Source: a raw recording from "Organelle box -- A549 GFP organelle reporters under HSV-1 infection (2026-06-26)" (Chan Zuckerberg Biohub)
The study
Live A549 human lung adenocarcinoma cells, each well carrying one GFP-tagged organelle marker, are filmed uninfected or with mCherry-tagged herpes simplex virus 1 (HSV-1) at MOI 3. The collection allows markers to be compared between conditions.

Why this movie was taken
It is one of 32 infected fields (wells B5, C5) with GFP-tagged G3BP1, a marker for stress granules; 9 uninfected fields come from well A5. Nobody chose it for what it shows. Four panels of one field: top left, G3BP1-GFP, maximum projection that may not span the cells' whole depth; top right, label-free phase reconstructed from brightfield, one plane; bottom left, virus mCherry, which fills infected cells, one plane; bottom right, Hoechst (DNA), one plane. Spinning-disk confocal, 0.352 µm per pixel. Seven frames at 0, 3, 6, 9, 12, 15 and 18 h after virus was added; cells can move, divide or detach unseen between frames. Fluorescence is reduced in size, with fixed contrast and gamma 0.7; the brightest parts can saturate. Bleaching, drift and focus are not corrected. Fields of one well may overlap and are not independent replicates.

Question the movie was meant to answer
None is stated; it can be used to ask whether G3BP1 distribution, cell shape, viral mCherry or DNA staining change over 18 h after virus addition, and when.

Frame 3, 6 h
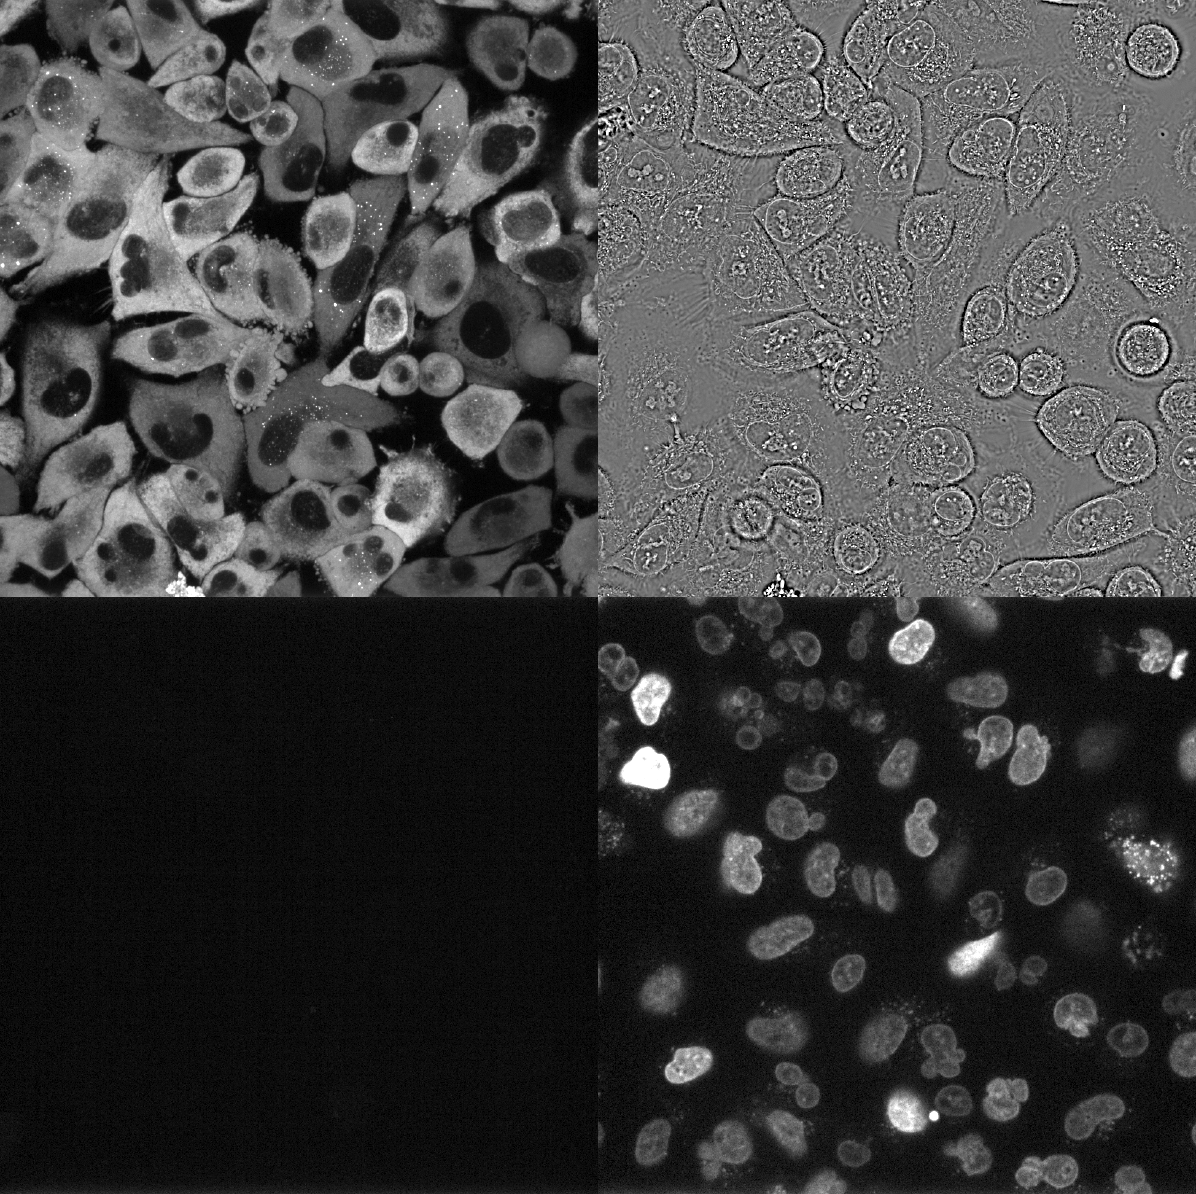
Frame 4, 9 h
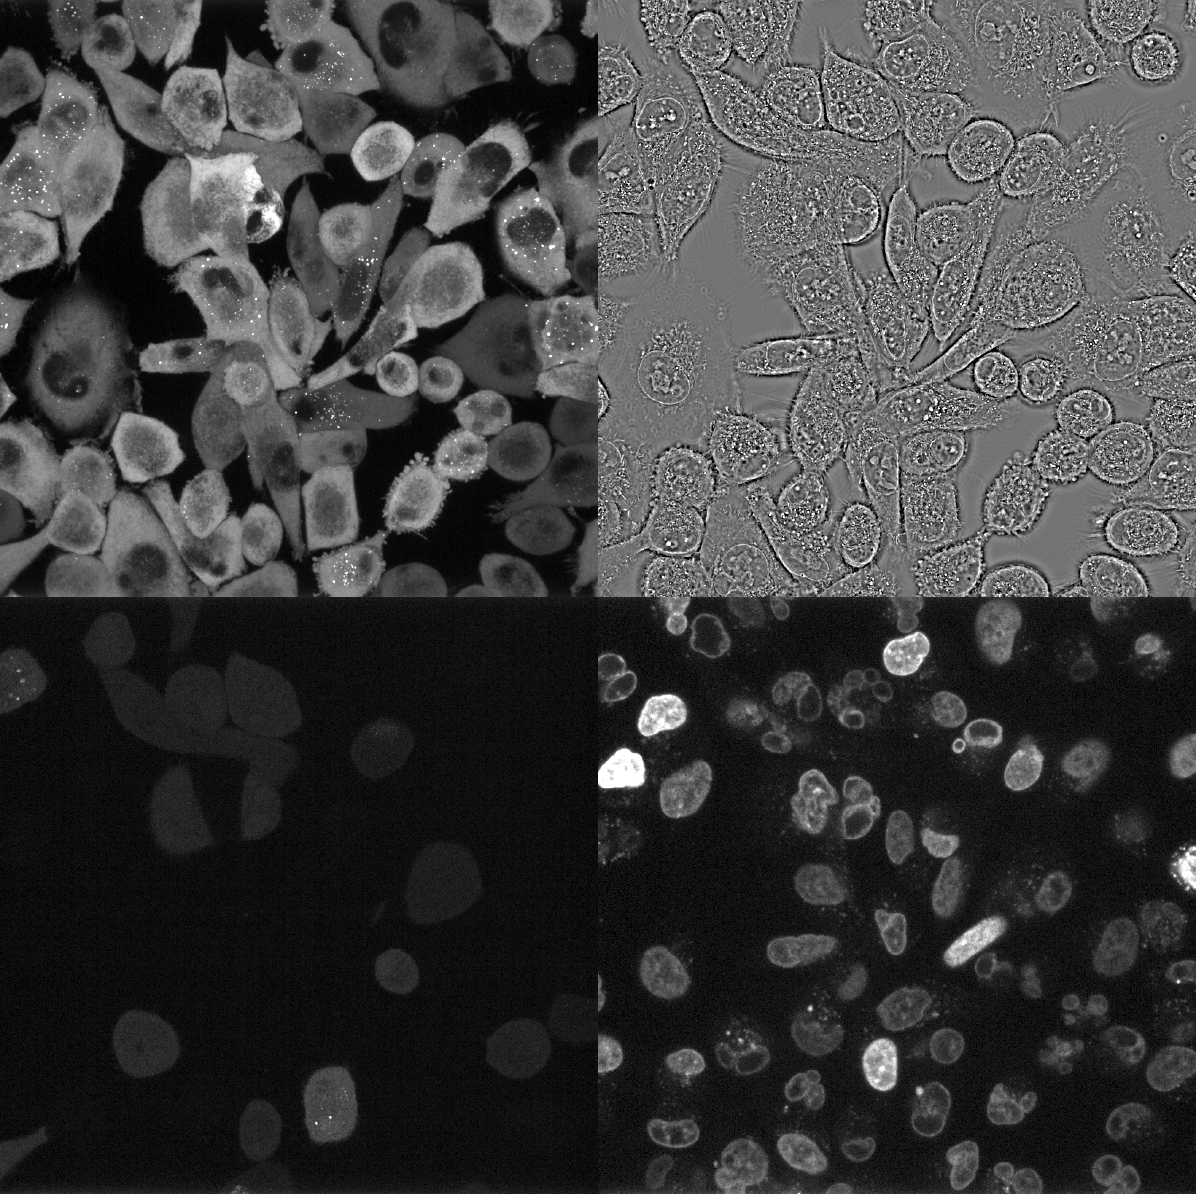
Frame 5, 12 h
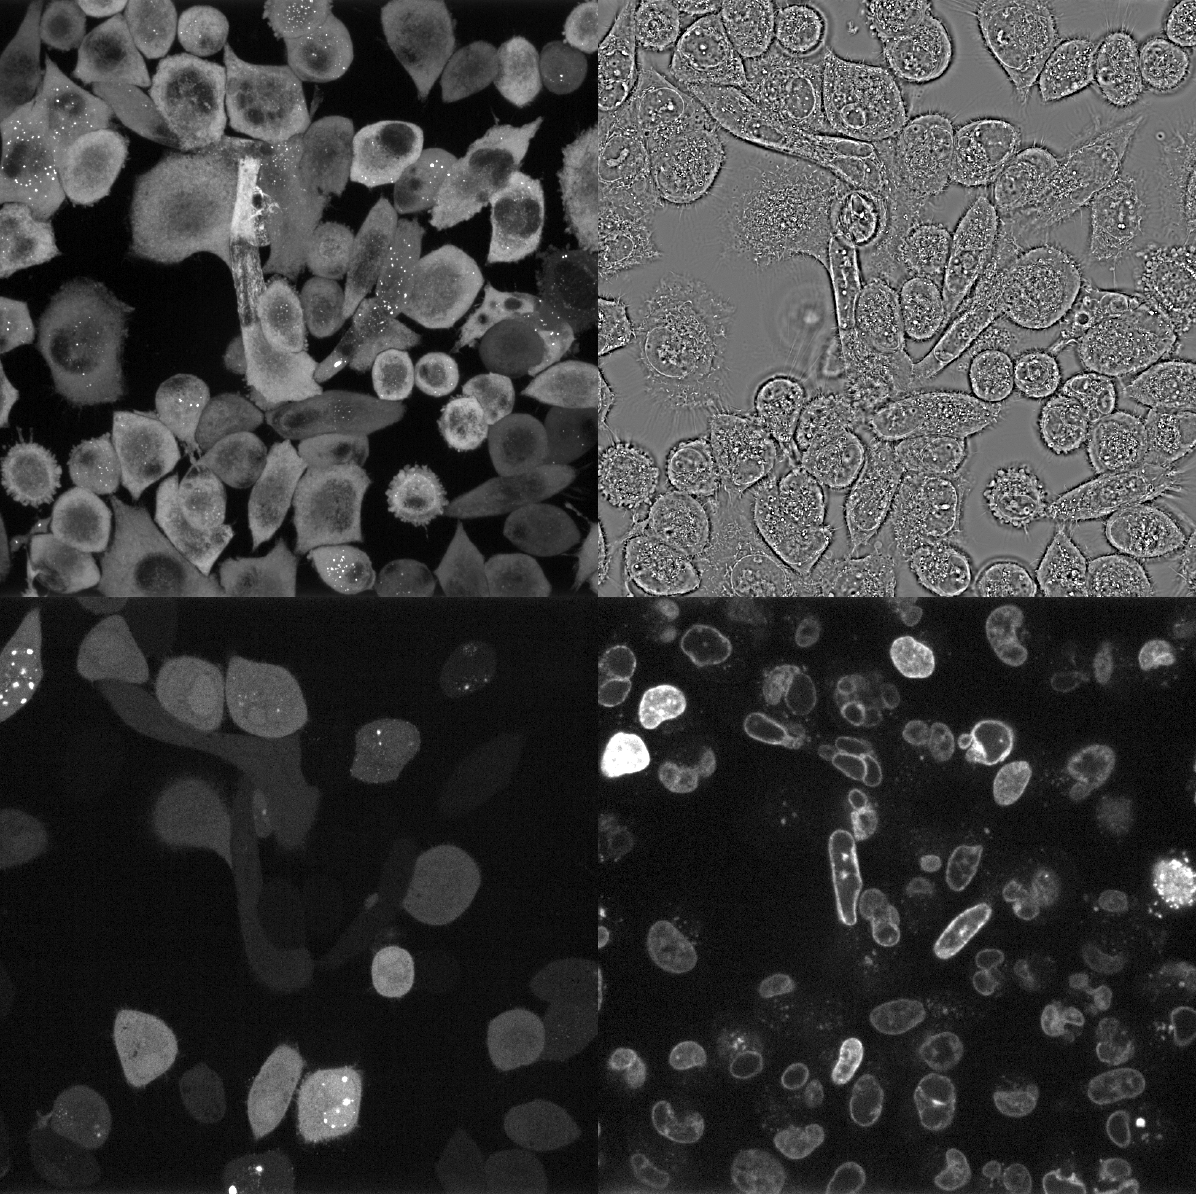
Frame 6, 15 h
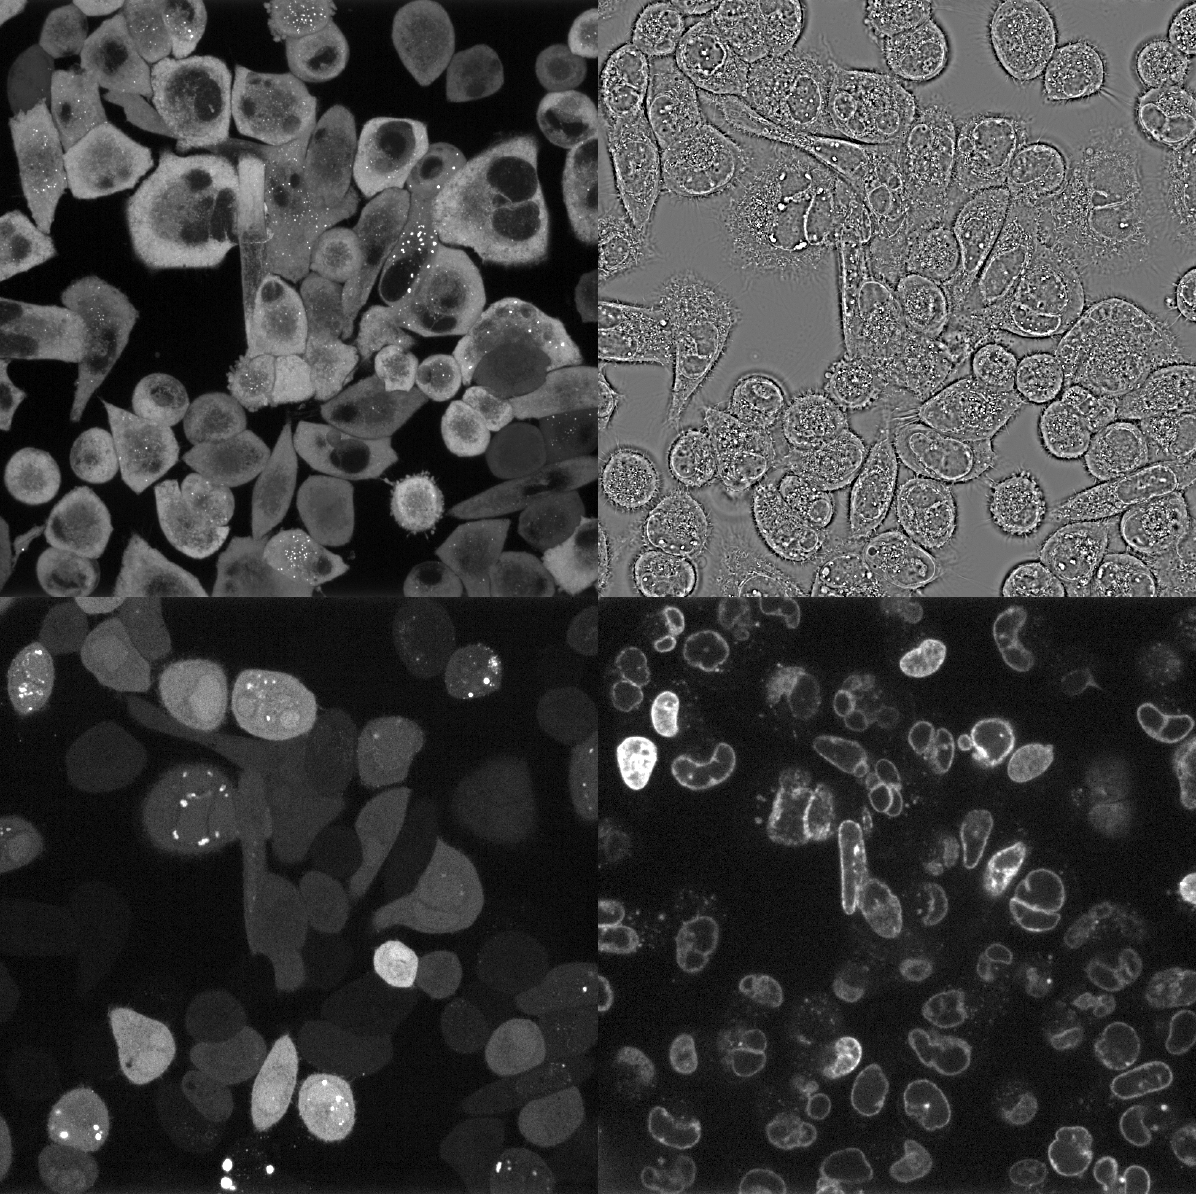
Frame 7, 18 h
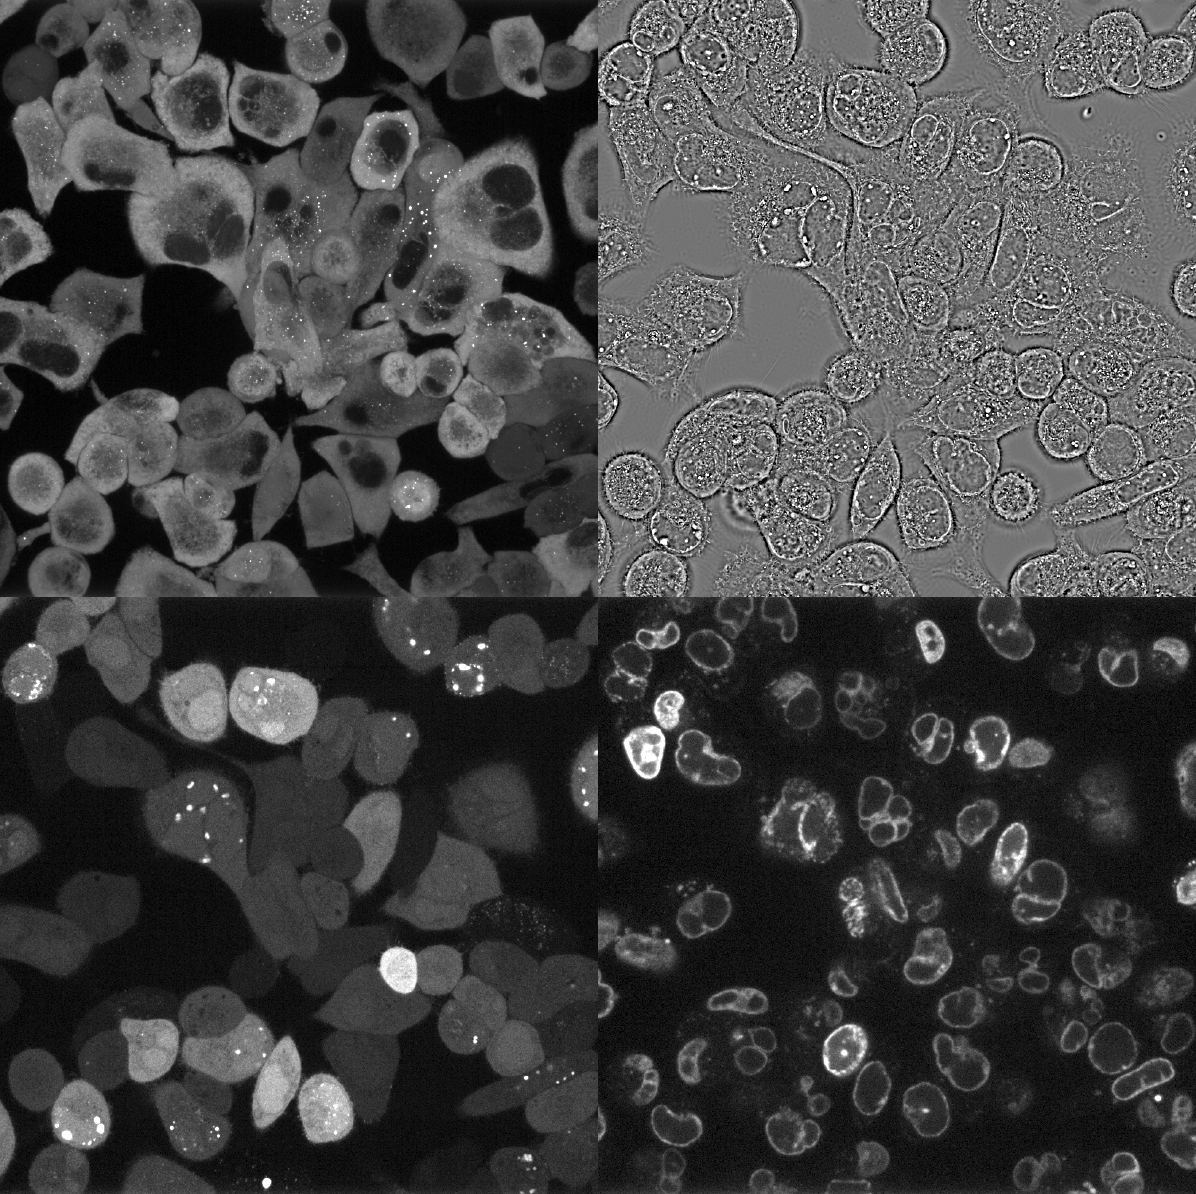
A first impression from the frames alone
Persistent coarse G3BP1 granules mark a cell whose viral expression stalls at a low level. Seen: at 15 h the granular spindle is weakly mCherry-positive and at 18 h it keeps its coarse granules with little reporter gain. The smooth neighbour is several-fold brighter and lacks coarse granules. Across the field the brightest reporter cells carry the fewest puncta. Inference: durable granules may restrain viral translation, or weak infection may fail to supply enough antagonist to dissolve them. Coexistence in one cell shows that granules do not exclude viral expression, so a threshold is possible.

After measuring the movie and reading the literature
Granule-bearing cells more often stay virus-dim
In herpes-infected cultures, cells that showed several G3BP1 granules while still lacking the viral red reporter at 12 h were more often still dim at 18 h (7 of 9, against 10 of 38 without granules), but most of the dim ones no longer had many granules by then, and the one cell said to have stalled is a single, imperfectly tracked case.

Tests that the causal claim needs, nascent translation, eIF2alpha phosphorylation, viral genome load and ISRIB or G3BP1/2 knockout, cannot be made on these films. The slope test that could be made was mixed: 5 of 12 overlapping windows were negative at p<0.05, and most slow risers lacked granules. Whether granules restrain the virus is untested.

HSV-1 usually keeps stress granules from accumulating (review). Here, 14-18 of 230-249 cells per time point in four infected fields have at least eight G3BP1 spots, from 6 h on, against 0-1 of 48-91 in two control fields.

The pair first described is partly as stated. The granular spindle reads 5.2, 6.7 and 7.0 in mCherry at 12, 15 and 18 h; its neighbour goes from 0.85 to 27.9 to 66.4. At 15 and 18 h the weak signal fills the granular cell's own outline, so granules and reporter appear together in one cell. But the granules seen at 9 h belong to the neighbour, which had 14, 13 and 1 coarse spots at 6, 9 and 12 h and then became bright. The granular cell's 12 to 15 h identity was judged by eye, over about 70 px, and its 12 h outline may hold two cells. This is one case.

Across the four infected fields, reporter-negative cells with at least five spots at 12 h were still low at 18 h in 7 of 9 cases, against 10 of 38 others (within-field permutation p 0.006). Matching start brightness more tightly leaves 7/9 against 2/11 (p 0.022). Against this, leaving out B5_0 gives p 0.13; two of the nine may be one cell; 7/16 granular and 26/64 other cells were lost in tracking; C5_3 contributes none, its granular cells being reporter-positive; and only 2 of the 7 low cells still had five spots at 18 h. Early granules, not lasting ones, are what associates with low reporter. Thresholds were chosen after seeing the data, and fields are not independent replicates.

The maximum projection can assign an overlying cell's spots to the wrong cell, and the single mCherry plane can misjudge cells of different height. These could weaken or create part of the association; they do not readily explain spots missing from controls.

The cautious reading is a minority of exposed cells in a restrained, late or failed infection, with granules as a marker. The nearest opened paper shows granules tracking with reduced viral protein in G3BP1-GFP A549 cells with Sendai virus; only the HSV-1 setting remains new, and a relevant VHS paper could not be read.

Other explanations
1. Weak, late or failed infection, or a bystander response, with granules a by-product (about 0.4). FOR: five of six hand-tracked granular cells stayed near zero (<=4.3) to 18 h; paracrine G3BP1 granules are known for another virus. AGAINST: the focal cell does express reporter, and the sixth hand-tracked cell reached 10.9. Needed and not possible here: viral genome or immediate-early protein per cell.
2. Viral antagonists dissolve granules, so successful expression removes them (about 0.35; compatible with 1). FOR: the neighbour's coarse spots fell 13 to 1 between 9 and 12 h, before its reporter clearly rose (n=1). AGAINST: several low cells also lost their spots without becoming bright, and strongly positive granular cells exist in C5_3. Three-hour sampling cannot order the events.
3. Cell state or poor health drives both (about 0.25). FOR: the focal nucleus is unusually Hoechst-bright and the cell changes shape. AGAINST: GFP level does not explain spot count (rho -0.11 to 0.06). Health was not measured.
4. Tracking, projection or focus artefact for the focal stall (about 0.2). mCherry is one plane, so height or overlap changes could lower one cell's value; GFP is a maximum projection, so spots of an overlying cell can be assigned to the wrong cell. These two cells are far below mCherry saturation and the separate outlines argue against it for the 15 and 18 h contrast, not for the 12 h link.
Probabilities overlap where the rivals are compatible.

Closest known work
NEAREST, opened at matched passages: PMC10695362. G3BP1-GFP A549 cells filmed with reporter Sendai virus; granules form and dissolve dynamically, correlate with reduced viral protein per cell, and granular cells show translation inhibition. Same: cell line, marker, live reporter, single-cell inverse relation. Differs: RNA virus with copy-back genomes; reporter was seen first and then lost in granular cells; translation measured. What is left as new: only the HSV-1 setting and the modest association at 9-12 h.
Also opened at passages. PMC4810271: review; granules not observed with HSV-1 F and KOS, late granules with vhs-defective HSV-1. Here a minority of cells has G3BP1 spots with a tagged virus of unstated strain. 
PMC6570482: HSV-1 live imaging and single-cell sequencing; variable onset and rate, antiviral response in rare abortively infected cells; fibroblasts, no granule marker in the passages read. 
PMC12011305: HSV-1 with ADAR1 depletion, including A549; PKR/eIF2alpha arrest and ISRIB rescue; bulk assays in the passages read. 
PMC8976915: paracrine granules in bystander cells, feline calicivirus. 
PMC6821131: background that vhs-null mutants trigger PKR and stress granules in restrictive cells. 
PMC9925369: no HSV-1 result in the passages returned. 
NOT OPENED: PMC6052315 (Burgess and Mohr 2018, VHS and stress granules) is outside the collection; it could already contain the HSV-1 case.

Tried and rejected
Contrast-only spot counters marked cell edges and gave high counts in uninfected cells; replaced by the flat-ring detector, then checked per cell in controls. Red under clustered spots was inconsistent between fields and frames (fraction below the cell median 0.00-1.00). GFP level as driver of spots: no relation. Onset-matched slope test: 0-7 granular cells per window, mixed outcome. 'Persistent granules' as the correlate of low expression: not supported by counts (2/7 and 3/6 kept >=5 spots). My earlier phrase '78-fold rise' is dropped because the starting value, 0.85, is close to background. Not run because the data do not exist here: eIF2alpha phosphorylation, nascent protein, viral genome load, ISRIB or G3BP1/2 knockout, finer time sampling. Not done: the other 28 infected fields.

